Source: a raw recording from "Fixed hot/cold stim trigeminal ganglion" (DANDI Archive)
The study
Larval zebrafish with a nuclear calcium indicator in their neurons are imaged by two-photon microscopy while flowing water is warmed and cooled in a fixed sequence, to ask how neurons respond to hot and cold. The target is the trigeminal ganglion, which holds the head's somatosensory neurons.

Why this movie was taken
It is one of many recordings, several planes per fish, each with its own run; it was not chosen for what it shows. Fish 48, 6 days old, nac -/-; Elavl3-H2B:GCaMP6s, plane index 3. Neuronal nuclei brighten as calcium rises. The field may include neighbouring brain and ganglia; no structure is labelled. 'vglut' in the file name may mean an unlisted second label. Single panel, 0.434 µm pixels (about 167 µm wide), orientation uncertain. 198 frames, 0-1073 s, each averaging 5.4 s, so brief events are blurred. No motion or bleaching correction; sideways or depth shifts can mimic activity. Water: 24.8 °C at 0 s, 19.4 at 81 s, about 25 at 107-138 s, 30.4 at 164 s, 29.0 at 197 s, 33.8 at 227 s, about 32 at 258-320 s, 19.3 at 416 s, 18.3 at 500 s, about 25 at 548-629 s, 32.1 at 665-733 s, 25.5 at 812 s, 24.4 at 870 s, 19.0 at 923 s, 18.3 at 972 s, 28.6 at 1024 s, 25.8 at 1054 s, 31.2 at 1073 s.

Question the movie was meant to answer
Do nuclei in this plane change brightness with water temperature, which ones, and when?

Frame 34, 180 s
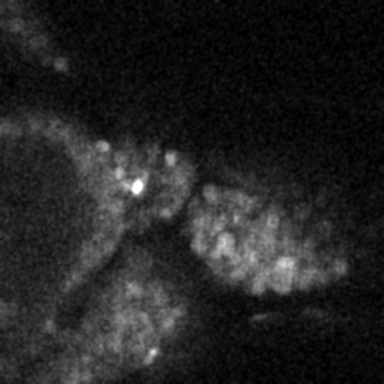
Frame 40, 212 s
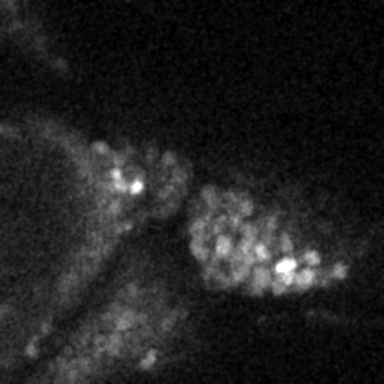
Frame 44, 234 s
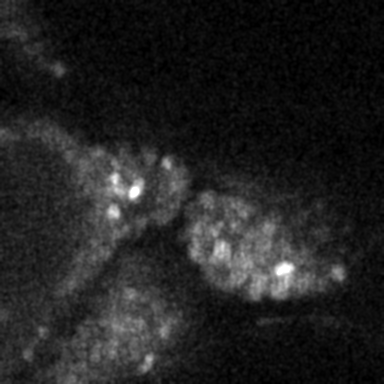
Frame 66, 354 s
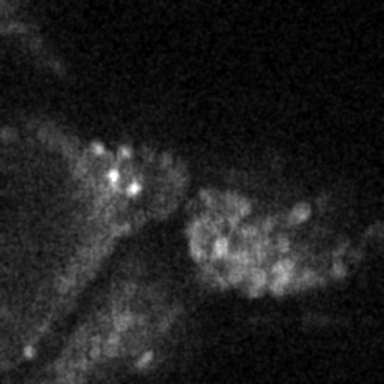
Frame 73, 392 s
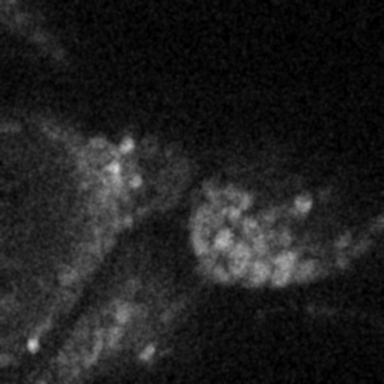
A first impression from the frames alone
Different group volleys recruit different members: one mid-ganglion neuron joins strongly only in the two volleys that come with head movement. Seen: the sheets show a fixed roster of nuclei in the volleys, at matching positions relative to the central nucleus. The mid-ganglion nucleus nearer the tip is distinct at 212, 654, 730, 1008 and 1073 s. Its neighbour on the central-nucleus side is intense only at 654 and 1008 s, at most weak at 730 s, and does not stand out at 212 or 1073 s. The notes place abrupt head movement at 654 and 1008 s and a stable quiet pattern at 730 s. Inference: the subset may mix a warm-driven core with neurons recruited by touch or by the fish's own movement. The added neuron could instead have a higher threshold for warming rate. This would help separate heat from movement without a second experiment.

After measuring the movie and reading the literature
Head-ganglion cells fire together when the head jolts
In one baby zebrafish, groups of neurons in the head's touch-and-temperature ganglion flashed together, usually but not always within a few seconds of a small head jolt, and the cell picked out by the first reader was simply brightest in the two biggest flashes rather than a special movement-only member.

What cannot be tested comes first. There is no tail, touch or paralysis record, and each frame averages 5.4 s, so whether firing precedes or follows movement is unknown. Movement here means a small jump of the tissue.

A set of nuclei in this ganglion flashes together in 8 volleys. The first reader proposed that one mid-ganglion nucleus joins strongly only in the two volleys with head movement. The brightness difference is real: about +0.65 at frames 121 and 186, against +0.05 to +0.23 in the other six. Focus change does not explain it, since quiet tissue matches between epochs and the nucleus has steady resting brightness. But it is not absent elsewhere: it exceeds 5 sd in 4 of the other 6 volleys, including 212 s. Nor is it special. Its ranking across volleys equals that of the mean of the other roster cells, and 4 of 5 cells show such grading; its neighbour is the exception. One event of variable size, sampled by cells of different gain, explains this without a separate movement class.

Does event size follow movement? Inside the ganglion, frames 186 and 121 are the two largest jumps of 198. Outside it, this movie gives only marginal support: 2 of 6 strict volleys are above the 80th percentile and 3 are below the median (p=0.29, or 0.026 for the same frame alone). The support comes from two other planes of this fish, using volleys defined from cell traces and movement from tissue outside the ganglion: 7 of 8 volleys in plane 0 and 7 of 10 in plane 4 are above the 80th percentile. Pooled over the three planes, 16 of 24, p=0.001 even against a local jitter that keeps slow temperature and drift. Plane 5 and fish 42 were negative with few events; fish 98 was not reliable. The coupling is therefore shown in one fish.

Two of the 24 volleys are in cold water, at 19.6-19.9 °C. The core nuclei of planes 0 and 4 fire in them about as in warm volleys, so those cells are not purely warm-driven. This movie has no cold volley, so this is not shown for the inner nucleus. Membership also varies: two plane-0 cells fire strongly only in the cold volley. A separate bright pair stays on through both hot plateaus, so temperature signals exist beside the volleys.

Touch or strain from the fish's own movement is the favoured cause, by inference; warm cells that provoke the movement remain the main rival, as 22 of 24 volleys are warm. The nearest opened paper reports graded trigeminal touch responses and unexplained spontaneous transients (PMC10423815), without self-movement or temperature. The key heat-circuit paper could not be opened. The result is an expected kind of signal, useful as a caution when reading thermal tuning here.

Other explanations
1. Warm-sensitive or nociceptive cells fire and provoke the movement. About 0.25. For: 22 of 24 volleys are warm; movement and firing cannot be ordered at 5.4 s. Against: 2 cold volleys with core cells; volleys on flat plateaus at 59, 129, 135 (about 0 C/s).
2. First reader's warm-driven core plus movement-recruited extras, for this plane. About 0.1. For: outer is less graded than inner (rho 0.40 against 1.0); no cold volley in this movie. Against: inner exceeds 5 sd in 4 of 6 weaker volleys and shares its grading with tipA, tipB and tipC; planes 0 and 4.
3. Inner has a higher threshold for warming rate. About 0.03. Rate 0.12 C/s at 186 (large response), 0.35 at 198 (almost none), 0.35 at 183 (none).
4. Depth or sideways shift artefact. About 0.04. Jumps at frames 37, 189 and 160 give no clear inner response (+0.03 to +0.07); tissue match 0.96-0.99. Some motion contamination is visible as blue areas in plane 4 difference images, so small amplitudes there are uncertain.
5. Spontaneous transients unrelated to movement. About 0.03 as a full account, but it may cover some of the 5 of 24 low-movement volleys.

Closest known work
Nearest opened: PMC10423815, larval zebrafish trigeminal GCaMP6s: two mechanosensory subtypes graded by touch speed, and strong spontaneous transients whose source is 'unclear' (intrinsic or efferent suggested). Same: abrupt, graded trigeminal transients. Differs: external touch, no temperature, no link to the fish's own movement in the passages read. Left as new: coincidence of group transients with jolts, at warm and (twice) cold temperatures, in one fish.
PMC5499942 (opened): silencing mechanosensory neurons including trigeminal slows swimming; recording sensory neurons during movement named as future work for Rohon-Beard cells. No trigeminal recordings in the passages read.
PMC4179717 (not opened, abstract): gating of a spinal interneuron during spontaneous movement; not ganglion.
PMC5985529 (Haesemeyer 2018) and PMC3893356 (Gau 2013): tried, not in the open collection; they could already contain movement-linked trigeminal activity.

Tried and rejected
Registration with active cells included overstated jumps; redone with them masked and outside the ganglion. Left-half ganglion registration ranked 186 first and 121 fifth, but 135 near last (192nd), which goes against movement at 135. Lower-left tissue ranked 198 first, 186 second and 121 only 25th. The block synchrony detector could itself pick up motion, so volleys were redefined from single-cell traces; coupling held in planes 0 and 4 but not for +-1 frame in the main movie. The detector was weak in dim planes, so the nulls for plane 5 and fish 42 carry little weight. Focus change and warming-rate threshold rejected.
Processing: 13 raw frames are averaged into one, which hides order and could merge a jolt with a separate burst; smoothing (1.2 px) mixes touching nuclei, so inner/outer amplitudes share some light; display clipping limits frame 121. None of these creates an isolated nucleus rising 24 sd at the unclipped frame 186.

